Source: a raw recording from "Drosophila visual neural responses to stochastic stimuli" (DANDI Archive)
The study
The authors image neurons of the motion-detection circuit in the optic lobe of living flies during visual stimulation. They alter ion channel expression in single cell types to ask how input timing affects the speed tuning of direction-selective T4 (light edges) and T5 (dark edges) cells.

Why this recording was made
It is one of many flies, from a female labelled as a genetic control (Mi1 driver, no manipulation), for comparison with manipulated flies. Mi1 excites T4. Two-photon imaging (930 nm) records GCaMP6f in T4 and T5, brighter as calcium rises. Left: fluorescence at fixed contrast. Right: change from each pixel's 25th percentile in this clip (dF/F, black -52.6%, white +576.9%). The clip covers 0 to 59.69 s in 195 frames, about 0.31 s apart, each averaging 4 raw frames; it is the start of a much longer session (raw frames 1-780 of 12762). Times assume 13 Hz; a series header says 3 Hz. The session included random gratings, but stimulus identity and times in this clip are not stored. Stripes or uniform flicker are probably stray stimulus light. Frames appear already motion-corrected, so margins or jumps may occur; bleaching is uncorrected. Scale and orientation are unknown; no structures are labelled. The clip was not chosen for its content.

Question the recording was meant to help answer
How do T4 and T5 calcium signals behave during visual stimulation in a control fly, and does fluorescence change in this clip, where and when?

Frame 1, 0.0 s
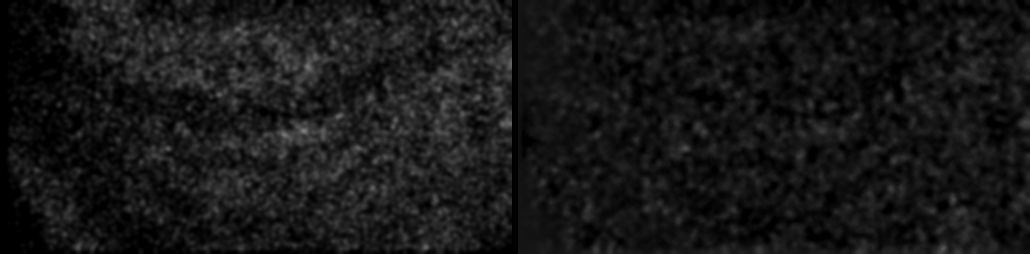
T4 and T5 are the fly's first strongly direction-selective neurons, and their calcium appears to be at rest as this clip opens. T4 dendrites in the medulla compare inputs from neighbouring points in space, including excitation from Mi1, and respond best to light edges moving one way; T5 does the same for dark edges in the lobula. From other work, four subtypes of each send axons to four lobula plate layers, one per cardinal direction. Depolarization opens voltage-gated calcium channels, and GCaMP6f reports the calcium that enters, smoothed over a few hundred milliseconds. The study asks whether changing input timing, by altering channels in cells such as Mi1, shifts speed tuning; this control fly has unmanipulated Mi1.

The labelled neurites form two broad, dim sheets separated by a curved, darker cleft, with an unlabelled zone at one edge. These are probably layered T4/T5 terminals in the lobula plate, though nothing here identifies the neuropil, and T4 and T5 share the reporter. The dF/F panel, close-up included, holds only fine speckle near baseline, with no layer or patch standing out. That fits little synchronous drive, but photon noise could hide weak activity, and the stimulus at this moment is unknown.

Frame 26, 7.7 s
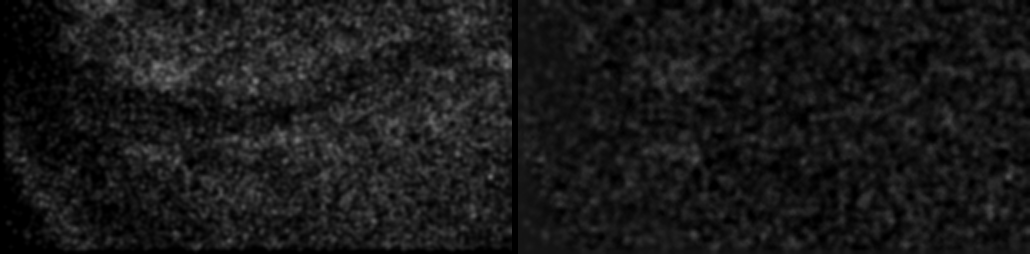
Small groups of T4/T5 neurites now produce brief, local calcium transients. By 1.2 s a row of patches brightens along one sheet, in the half farther from the unlabelled zone, while weaker patches brighten across the cleft. By 2.5 s these have largely faded, and a separate compact spot is bright deeper in the second sheet. By 3.7 s that spot too is near baseline. At 7.7 s only weak patches appear, nearer the unlabelled zone and on both sides of the cleft, barely above noise.

The patches rise while their neighbours stay dim, so tissue-wide brightening or stray light is unlikely. A rapid fall within about 1.3 s fits calcium being cleared after a short bout of channel opening. Because the lobula plate is retinotopic, the patches are probably columns viewing local moving edges, and near-coincident activity across the cleft suggests shared visual drive. Spontaneous activity remains possible, and neither T4 versus T5 nor preferred direction can be assigned.

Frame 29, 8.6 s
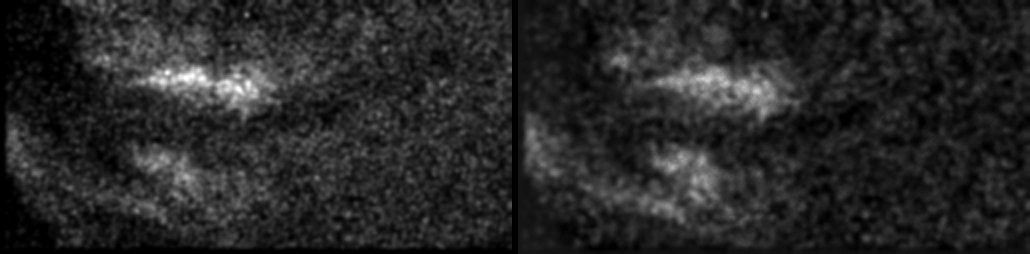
T4/T5 neurites now respond together in several bands, much more strongly than before and mainly in the half nearer the unlabelled zone. By 8.0 s calcium has risen in a patch of the second sheet and more weakly along the first sheet's margin at the cleft. By 8.3 s the first sheet has a second active patch farther from the unlabelled zone, and by 8.6 s the two merge into the brightest band. The second-sheet patch dips slightly, then recovers, while a thinner strip along that sheet's outer side strengthens.

The staggered recruitment probably reflects a stimulus reaching neighbouring retinotopic columns in turn, though differing response strengths or GCaMP6f's slow rise could look similar. Sustained calcium suggests continuing drive. The far half stays near baseline, arguing against stray light. The separate strip suggests the second sheet contains more than one layer, perhaps terminals of different direction-tuned subtypes, but their preferred directions remain unknown.

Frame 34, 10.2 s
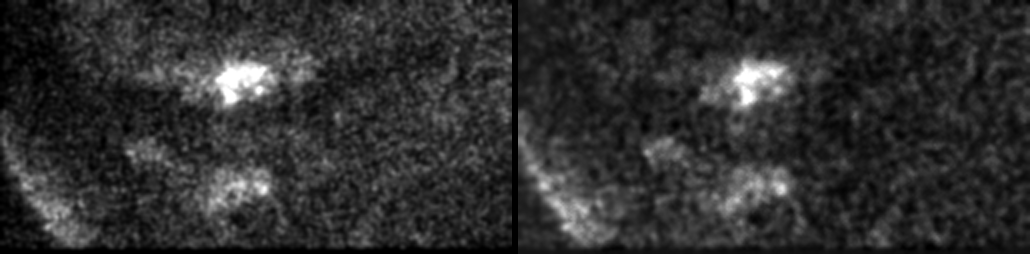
T4/T5 activity now shifts along both sheets, away from the unlabelled zone. In the first sheet, calcium in the neurites nearer that zone peaks at 8.9 s and falls in steps to about a third of that rise by 10.2 s, while the farther end stays active and is a compact, intense patch by then. Across the cleft, the earlier patch shrinks to a weak remnant as a new one, faint from 8.9 s, becomes distinct farther along, roughly opposite the first sheet's patch.

Decline at one end with persistence or growth at the other weakens the idea that the staggering was only slow GCaMP6f rise. It fits a stimulus crossing the retinotopic map, with calcium cleared from columns it has left, though separate stimuli in succession remain possible. The second sheet's outer strip instead becomes concentrated along the margin beside the unlabelled zone, so its terminals probably have different direction preferences or view another region. The sharp final brightening may be partly exaggerated, since neighbouring frames differ in blur.

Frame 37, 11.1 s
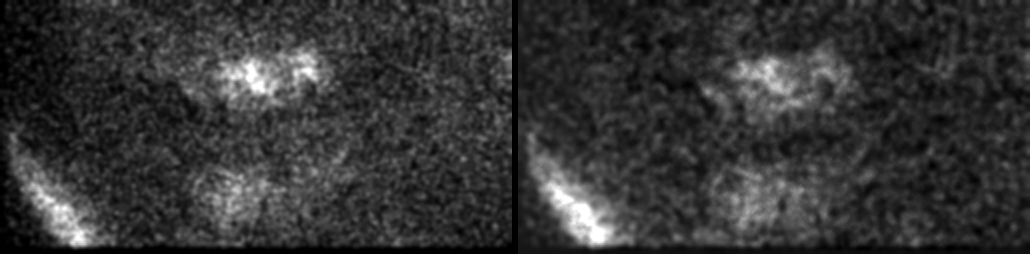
The T4/T5 terminals in the strip beside the unlabelled zone now take over as the most strongly active group. Their calcium climbs through 10.5 and 10.8 s and is still rising at 11.1 s, most intensely toward the strip's deeper end, while its shallower end has stopped rising. The second sheet's newer patch keeps its total signal and only looks softer in the blurred frames; its remnant nearer the unlabelled zone is lost. The strip's later peak suggests its own drive, perhaps from another direction subtype or another part of visual space. It may even be a separate layer rather than the second sheet's edge.

In the first sheet, activity keeps extending away from the unlabelled zone: a neighbouring group, faint at 10.2 s, is a distinct patch by 10.8 s and persists. The original patch remains active but less intense, which fits calcium clearance as a stimulus moves on. Its apparent spreading at 10.5 and 11.1 s follows frame-to-frame blur, so it is not evidence of calcium spread. Even the unlabelled zone is slowly brightening, so a field-wide part of the rise is probably stray stimulus light rather than calcium.

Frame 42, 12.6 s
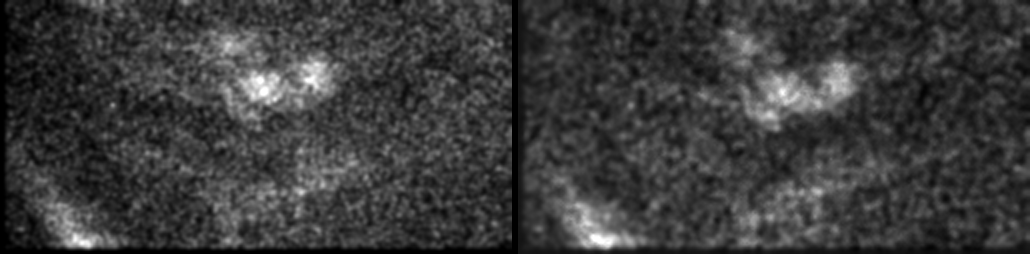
T4/T5 terminals in the strip beside the unlabelled zone now lose their drive, while first-sheet activity persists. The strip stays strongly active through 11.7 s, then its calcium falls over about a second, its shallower end fading first until a weaker remnant is left at the deeper end by 12.6 s. The shallower end also rose first, so activity has swept along the strip. The two first-sheet patches hold through 12.3 s, so bleaching or a loss of focus cannot explain the strip's decline. Probably a stimulus is leaving the columns that feed it, and calcium is being pumped out.

Second-sheet activity lengthens away from the unlabelled zone from 11.4 s, then weakens. At 11.7 s a thin line of neurites joins it on the side nearer that zone, shrinks to a spot by 12.0 s and is nearly gone by 12.6 s. Such a narrow line suggests a single terminal layer, briefly driven. A weaker group also appears on the first sheet's side away from the cleft, perhaps another layer. The late line breaks the general order, but the strip and both sheets have otherwise advanced in step, away from the zone or deeper, so one moving edge could explain most of this bout.

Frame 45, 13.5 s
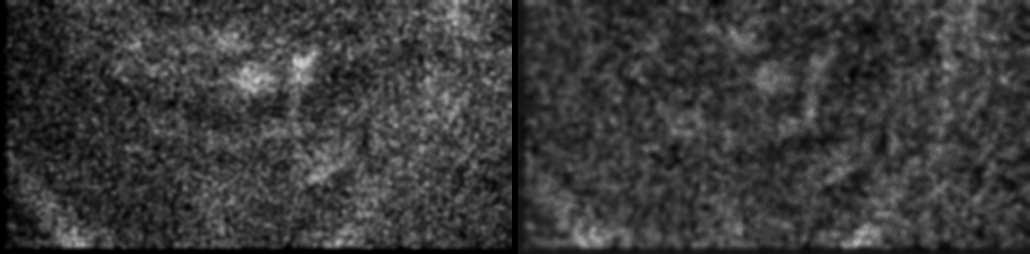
The T4/T5 groups active since about 8 s now lose their drive, and calcium falls in both sheets and the strip. In the first sheet, the neurites linking the two patches along the cleft fade by 12.9 s while the patch cores stay active; the cores then drop sharply by 13.2 s, and by 13.5 s only about a quarter of their peak rise remains. The group on the side away from the cleft weakens after 12.9 s. The second-sheet band and the strip's remnant also fade.

Falling together across layers, the terminals have probably lost a shared visual drive, with pumps clearing calcium. Small shifts in tissue position may exaggerate the step after 12.6 s, but the decline continues afterward. One group goes the other way: a small patch at the second sheet's deep margin, in its far half, appears at 12.9 s and persists, so local drive has not ended everywhere. A faint rise at the far end remains uncertain. Meanwhile the unlabelled zone has reached more than three times its starting brightness. That is probably stray stimulus light, so the stimulus itself has probably grown brighter during this bout.

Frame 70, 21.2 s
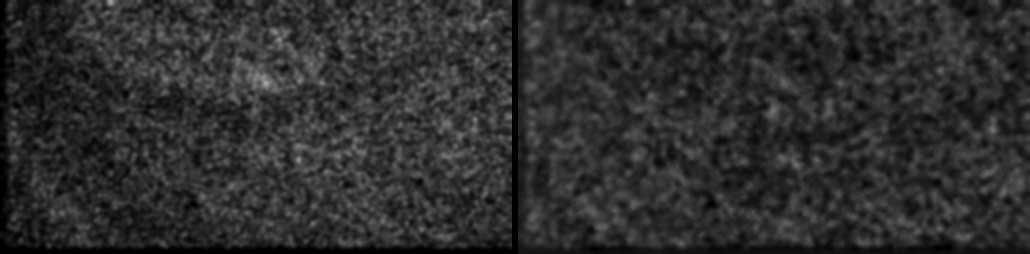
A narrow row of T4/T5 terminals now fires one last strong burst before local activity falls quiet. It begins at 14.2 s at the far end, with intense spots that are probably boutons or small clusters of terminals, together with the first sheet's far end. By 14.8 s it has extended along the second sheet's cleft margin toward the unlabelled zone, the reverse of the earlier advance. The first sheet just across the cleft is mostly dim, so this row is probably one layer, perhaps a subtype preferring another direction. The second sheet's deep-margin group also persists.

By 16.0 s the burst has collapsed. From 17.2 to 21.2 s no strong local response appears, but dF/F is not at baseline: it stays about 55-70% above it nearly everywhere. The unlabelled zone and cleft gain about as much light as the sheets, so this plateau is probably stray stimulus light, not calcium. A steady bright scene with no moving edge could explain the quiet. The first-sheet core, however, stands out more than before the bout, so some terminals may keep slightly raised calcium.

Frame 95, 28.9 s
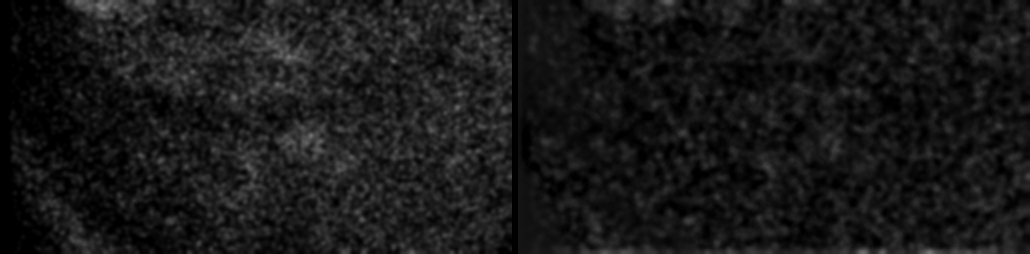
T4/T5 terminals go through a second bout of local activity, this time as the field-wide light falls; the unlabelled zone dims from about 21.5 s and is back to its starting level by about 26.5 s. If that light tracks the stimulus, dark edges and therefore T5 are the likelier drive, but this is a guess. At 23.4 s calcium rises in a small, elongated group beside the unlabelled zone, and by 24.3 s a spot is active at the far end. By 25.2 s the first group has faded, while two first-sheet patches and a more intense second-sheet patch at the cleft margin are active. The first sheet weakens by 26.5 s and the second sheet stays active through 27.7 s. By 28.9 s both are near baseline.

The cleft-margin activity moves from the far end toward the unlabelled zone, while first-sheet activity shifts the other way. Neighbouring lobula plate layers can prefer opposite directions (PMC5582866), so separate edges driving two layers would fit. One edge crossing a shared map would not produce opposite sweeps. The different decay times also suggest partly separate drives. A slightly wider dark margin marks tissue shift at the field's border.

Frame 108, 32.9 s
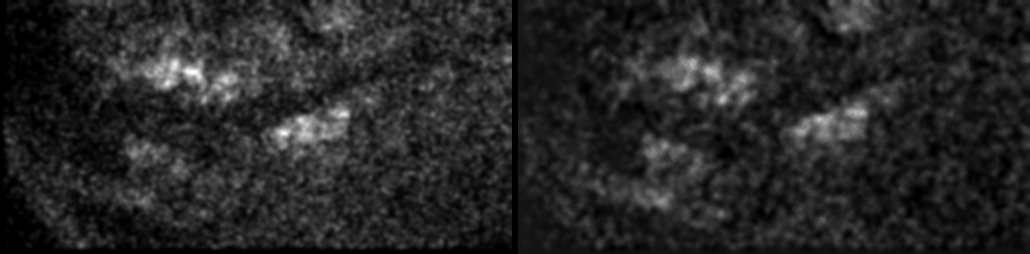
T4/T5 terminals come out of a short lull into a third bout, led by the second sheet's cleft margin. Its remnant first brightens again at 29.2 s, a small local response that fades by about 30.8 s, and the population is near baseline at 31.7 s. By 32.3 s a compact spot is active at the far end of the cleft margin, where the burst at 14.2 s began, with a weaker first-sheet spot nearby and a faint row nearer the unlabelled zone. At 32.6 s the cleft-margin patch is clear while the first sheet is still faint. By 32.9 s the far spots have faded and calcium is high in that patch, in a clumpy first-sheet band nearer the unlabelled zone and, less strongly, in two groups deeper in the second sheet. Another patch lies on the first sheet's side away from the cleft.

Activity again passes along the cleft margin from the far end toward the unlabelled zone, as at 14-15 and 24-28 s, so this layer probably responds to an edge moving that way. Recruitment of the other groups within one or two frames suggests several direction subtypes or regions. Much of the far half stays quiet, arguing against stray light for these local rises.

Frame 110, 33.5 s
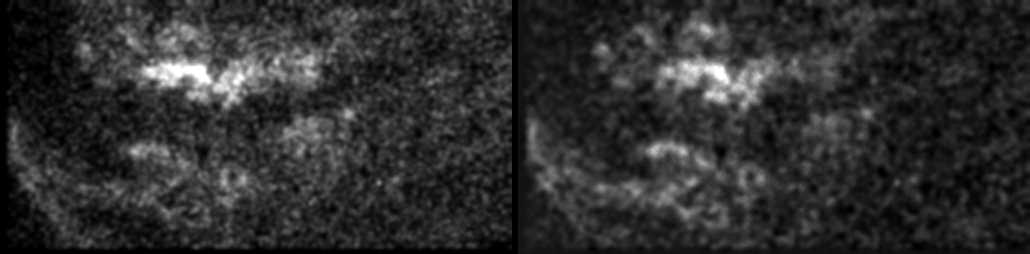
T4/T5 drive now shifts across the cleft: calcium climbs further in the first sheet while the second sheet's cleft-margin patch loses it. The first-sheet band strengthens and becomes nearly continuous by 33.2 s, stays intense at 33.5 s, and weaker activity extends along it away from the unlabelled zone. The second-sheet patch is clearly weaker by 33.2 s and fainter still at 33.5 s. Opposite changes in the same frames rule out a shared change in brightness or focus, so the layers recruited together at 32.9 s probably have separate drives, perhaps from different direction subtypes.

On the first sheet's side away from the cleft, the earlier patch fades as other small groups appear nearer the unlabelled zone, so local drive is moving there too. The deeper second-sheet groups stay active, with another small cluster by 33.5 s, which fits several local edges better than one sweep. The strip beside the unlabelled zone also begins to respond: its shallower end brightens by 33.2 s and remains bright at 33.5 s, well above the small rise in the unlabelled zone itself, so this is calcium and not only tissue shift.

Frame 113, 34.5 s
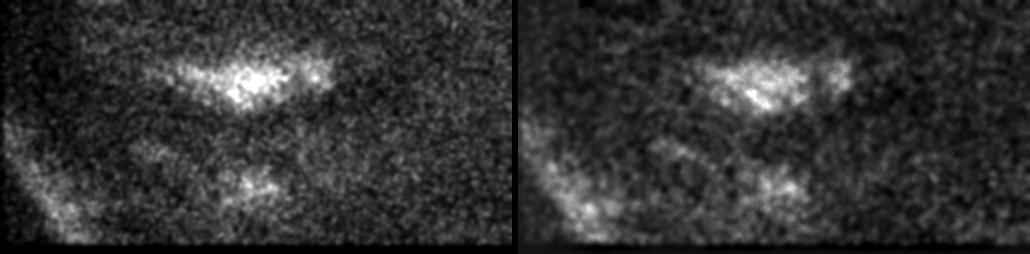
First-sheet T4/T5 drive now moves along the cleft, away from the unlabelled zone. A new patch appears at the band's farther end by 33.8 s and persists, while the strongest calcium passes from the nearer part to the middle by 34.2 s; by 34.5 s the nearer part has largely faded. The shift holds between equally sharp or equally blurred frames, so focus does not explain it. It resembles the sequence near 10 s and probably reflects an edge crossing the retinotopic map, though the far patch's early start suggests a second local stimulus.

In the second sheet, the cleft-margin remnant disappears and the deeper line nearer the unlabelled zone weakens, while a compact deep group farther along becomes distinct by 34.2 s and persists. The deeper part of this sheet therefore shifts the same way as the first sheet, unlike the cleft margin. The strip beside the unlabelled zone broadens and strengthens toward its deeper end, as at 10.5 s, and the field-wide light is rising again, as it did then.

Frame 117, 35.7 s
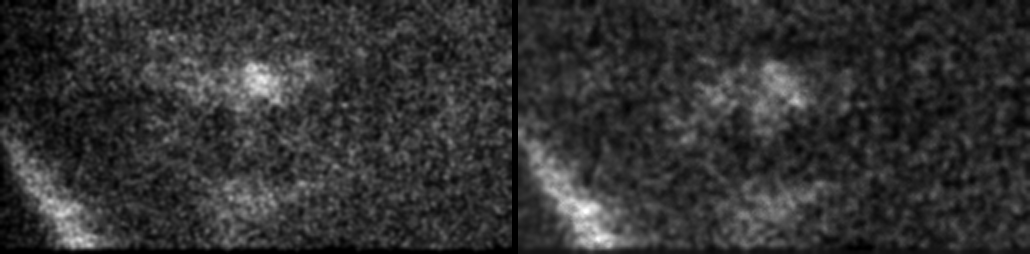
T4/T5 drive now leaves the first sheet while the strip beside the unlabelled zone becomes the most active group, much as at 11.1 s. The first-sheet band is still intense at 34.8 s, but its calcium then falls over about a second. The far patch and the nearer part fade most, leaving a weak core mid-band by 35.7 s. The decline holds between equally sharp (34.8, 35.4 s) and equally blurred frames, and the strip strengthens meanwhile and stays high, so focus or bleaching cannot explain it. Pumps are probably clearing calcium as an edge leaves the first sheet's columns, while another edge or direction drives the strip.

The whole activity pattern closely matches that seen about 24.6 s earlier, in the same terminals and nearly the same order, with the same accompanying rise in field-wide light. That points to a repeated stimulus rather than spontaneous activity, although stimulus times are not stored. The deep second-sheet group also weakens, with a faint row extending away from the unlabelled zone. Faint threads crossing the cleft, clearest in sharp frames, are possibly axons linking layers.

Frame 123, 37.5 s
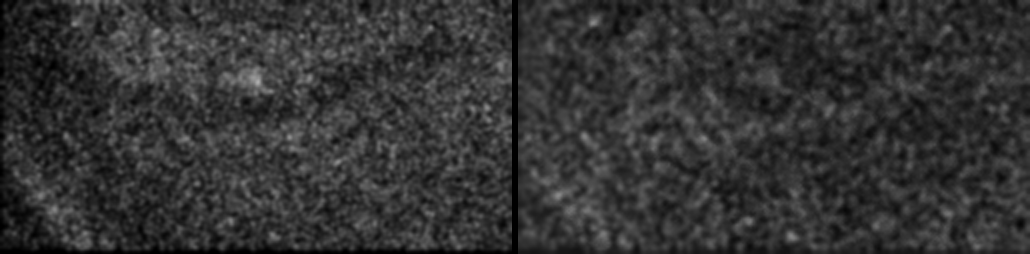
T4/T5 terminals in the strip beside the unlabelled zone now lose their drive, ending the third bout. Their calcium is still well above baseline at 36.0 s, then falls in stages. The shallower end fades most by 36.9 s, leaving a few bright spots at the deeper end, and by 37.5 s the strip scarcely stands out. Tissue shift affects 36.9 s, but the decline continues once the field returns. A fall spread over about 1.5 s probably means drive tapering off, perhaps column by column, rather than only GCaMP6f decay after an abrupt stop.

The deep second-sheet group is nearly gone by 36.6 s, and a weak cluster across the cleft from the first sheet lasts only from about 36.0 to 36.6 s. The first-sheet core lingers weakly, probably with a small residual calcium rise. Here the strip outlasts most first-sheet activity, whereas at 12.6 s it fell first. The bout is therefore not an exact copy of the first, but its pattern and order still match well enough to favour a repeated stimulus with variable response duration. Field-wide light has risen to its earlier plateau, so the whole field, unlabelled zone included, looks brighter without calcium.

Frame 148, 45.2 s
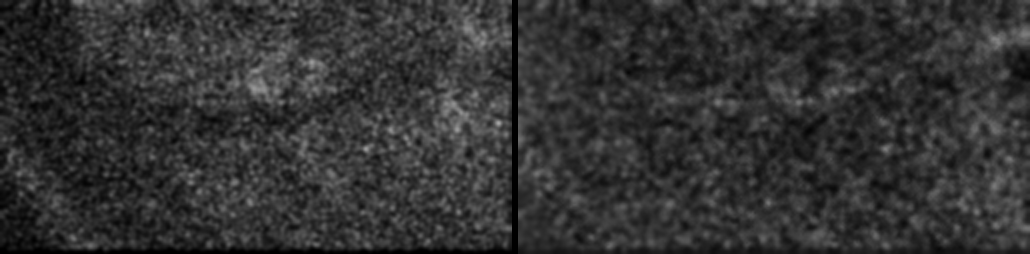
T4/T5 terminals stay quiet for about four seconds after the third bout, then a small group at the second sheet's far end fires nearly alone. From 38.8 to 41.2 s no patch stands out strongly, although dF/F is raised by about 70% across the field. The unlabelled zone is raised too, so this is probably stray stimulus light and not widespread calcium. Only the first-sheet core keeps a weak extra signal, as it did during the bright lull near 20 s but not in the dim one near 31 s; a small tonic response to light is possible.

From 41.8 s calcium rises in a patch at the far edge of the field and stays raised. At 44.3 s it is strongest, with thin, angular lines that are possibly neurites and a bright spot nearer the unlabelled zone, at the site where the cleft-margin activity of 14.2 and 32.3 s began. By 45.2 s it is almost gone.

Most other terminals stay dim, so an edge probably drove only a few columns, and the loss within about a second fits calcium clearance. Because the patch lies at the border, tissue moving in and out of view may contribute. A faint row along the first sheet's cleft margin at 45.2 s barely exceeds noise.

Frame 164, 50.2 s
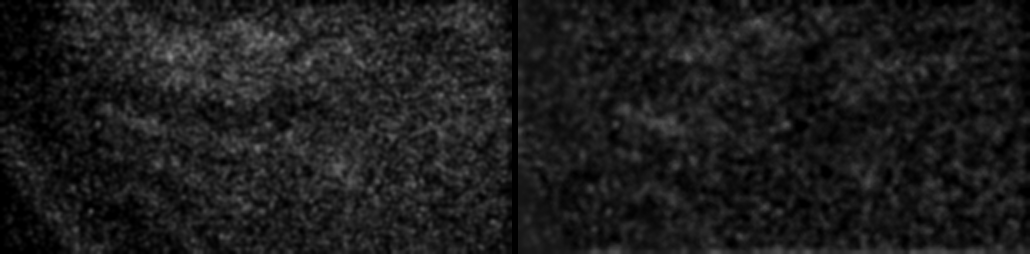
T4/T5 terminals go through a fourth bout, led by both sheets and finished within about four seconds, as the field-wide light falls again. The faint first-sheet row of 45.2 s is absent at 46.2 s and returns weakly at 46.5 s. By 46.8 s calcium has risen along the first sheet's cleft margin, in a spot across the cleft and in a deeper second-sheet patch. By 47.7 s the first-sheet margin is a longer band, and second-sheet activity remains patchy. The second sheet then weakens and is near baseline by 49.2 s, while first-sheet activity persists and reaches farther from the cleft.

Along the first sheet, activity shifts from the middle toward the unlabelled zone, the reverse of its movement near 10 and 34 s, though the responses are weaker. With the light falling instead of rising, a dark edge could be driving T5 here, but nothing in the signal identifies the cell type. Near-joint onset but unequal duration again suggests partly separate drives. The spread away from the cleft may mean another layer is recruited, though a focus shift could contribute. By 50.2 s the first sheet has collapsed, with calcium probably being cleared, but the loss of stray light exaggerates the drop. A small second-sheet group near the cleft, toward the unlabelled zone, seen from 49.8 s, is weakly active.

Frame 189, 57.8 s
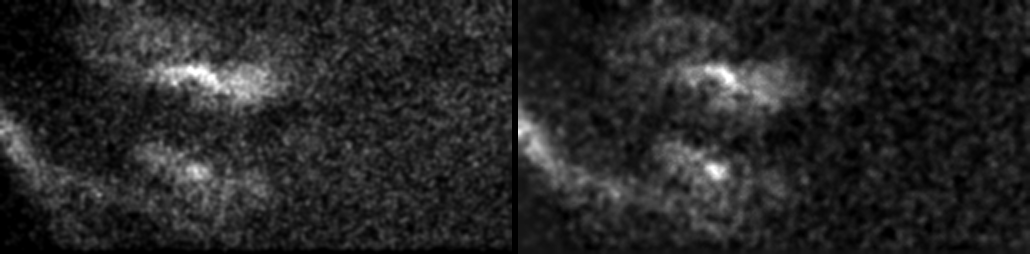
T4/T5 terminals go from a lull into a fifth bout, one of the strongest in the clip. First, activity moves to the far half: from 50.5 s a deep second-sheet spot and first-sheet patches become active, joined by cleft-margin patches, and all fade to near baseline by 52.6 s. First-sheet terminals in the far half fire once more at 53.5-53.8 s, with a weak echo at 54.5 s. Little stands out from 54.8 to 56.6 s.

At 56.9 s calcium rises in the first sheet's cleft margin, with a weaker spot opposite in the second sheet; the strip beside the unlabelled zone is clearly active from 57.2 s, and all three are strong by 57.8 s. The far half stays dim, so stray light does not explain these rises. The strip leads at its shallower end, as it did near 9 s, and the same groups respond about 24.6 s after the third bout and twice that after the first. Field-wide light is beginning to rise again as well. A repeated stimulus, probably an edge entering the part of visual space these columns share, fits better than coincidence.

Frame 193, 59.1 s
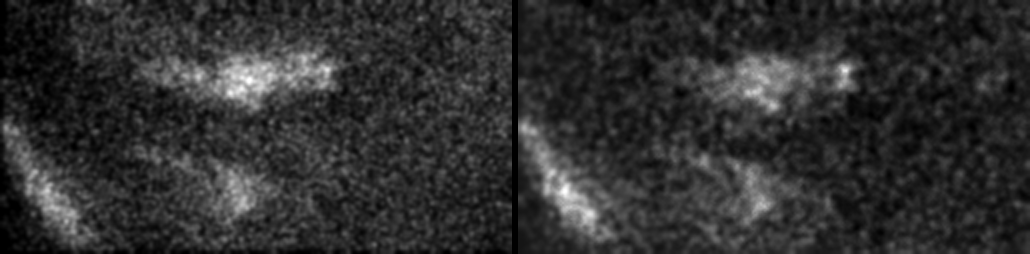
T4/T5 drive now travels along all three active groups within about 1.3 s. In the first sheet, the group nearer the unlabelled zone is strongest at 57.8 s and shares activity with a farther group at 58.2 s. Calcium then falls in the nearer group, while the farther one dominates by 58.8 s and a third, still farther, becomes distinct by 59.1 s. Across the cleft, the compact cluster fades as a patch farther along appears by 58.8 s. The strip's activity spreads to its deeper end, which is strongest by 59.1 s.

The first-sheet shift holds between the sharp frames at 58.2 and 58.8 s, so blur does not explain it, though tissue movement may contribute to the strip's change. Parallel shifts probably reflect an edge crossing a shared retinotopic map. The first and third bouts ran through these groups in the same directions, so the order is reproducible, which strengthens the case for one sweep repeated. A single edge would not be expected to drive opposite-direction subtypes strongly, so the active layers may prefer compatible directions; several edges remain possible.

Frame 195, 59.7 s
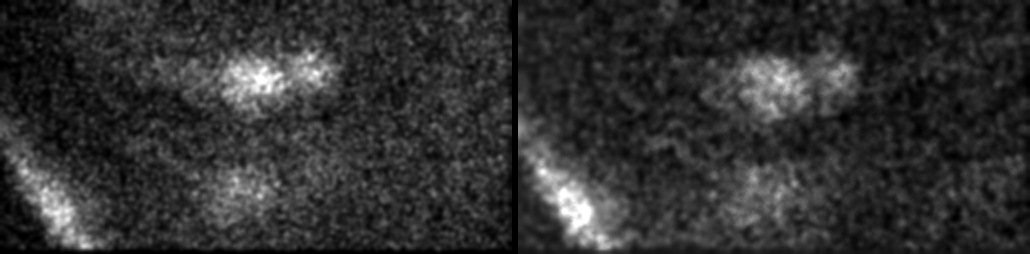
T4/T5 drive keeps moving the same way within each group, and the clip ends with the fifth bout still under way. In the first sheet, calcium falls further in the neurites nearer the unlabelled zone, while the middle patch stays strong and the farthest group remains active as a separate patch. The strip's deeper end becomes the most intense site by 59.7 s, its shallower end holding a lower, steady level. These changes hold between the similarly blurred frames at 59.1 and 59.7 s, so the clumpier look at 59.4 s is mostly sharper focus.

This supports an edge still crossing the retinotopic map, with calcium cleared behind it, although several local edges remain possible. The second sheet fits too: its thin row nearer the unlabelled zone is nearly lost while the patch farther along keeps its signal, only looking softer. The frame closely matches the pattern at 11.1 and 35.1 s, so this is the third pass of much the same sequence. Without stimulus times, the passes show reproducible, local, layer-specific activity in this control fly, but not speed or direction tuning.

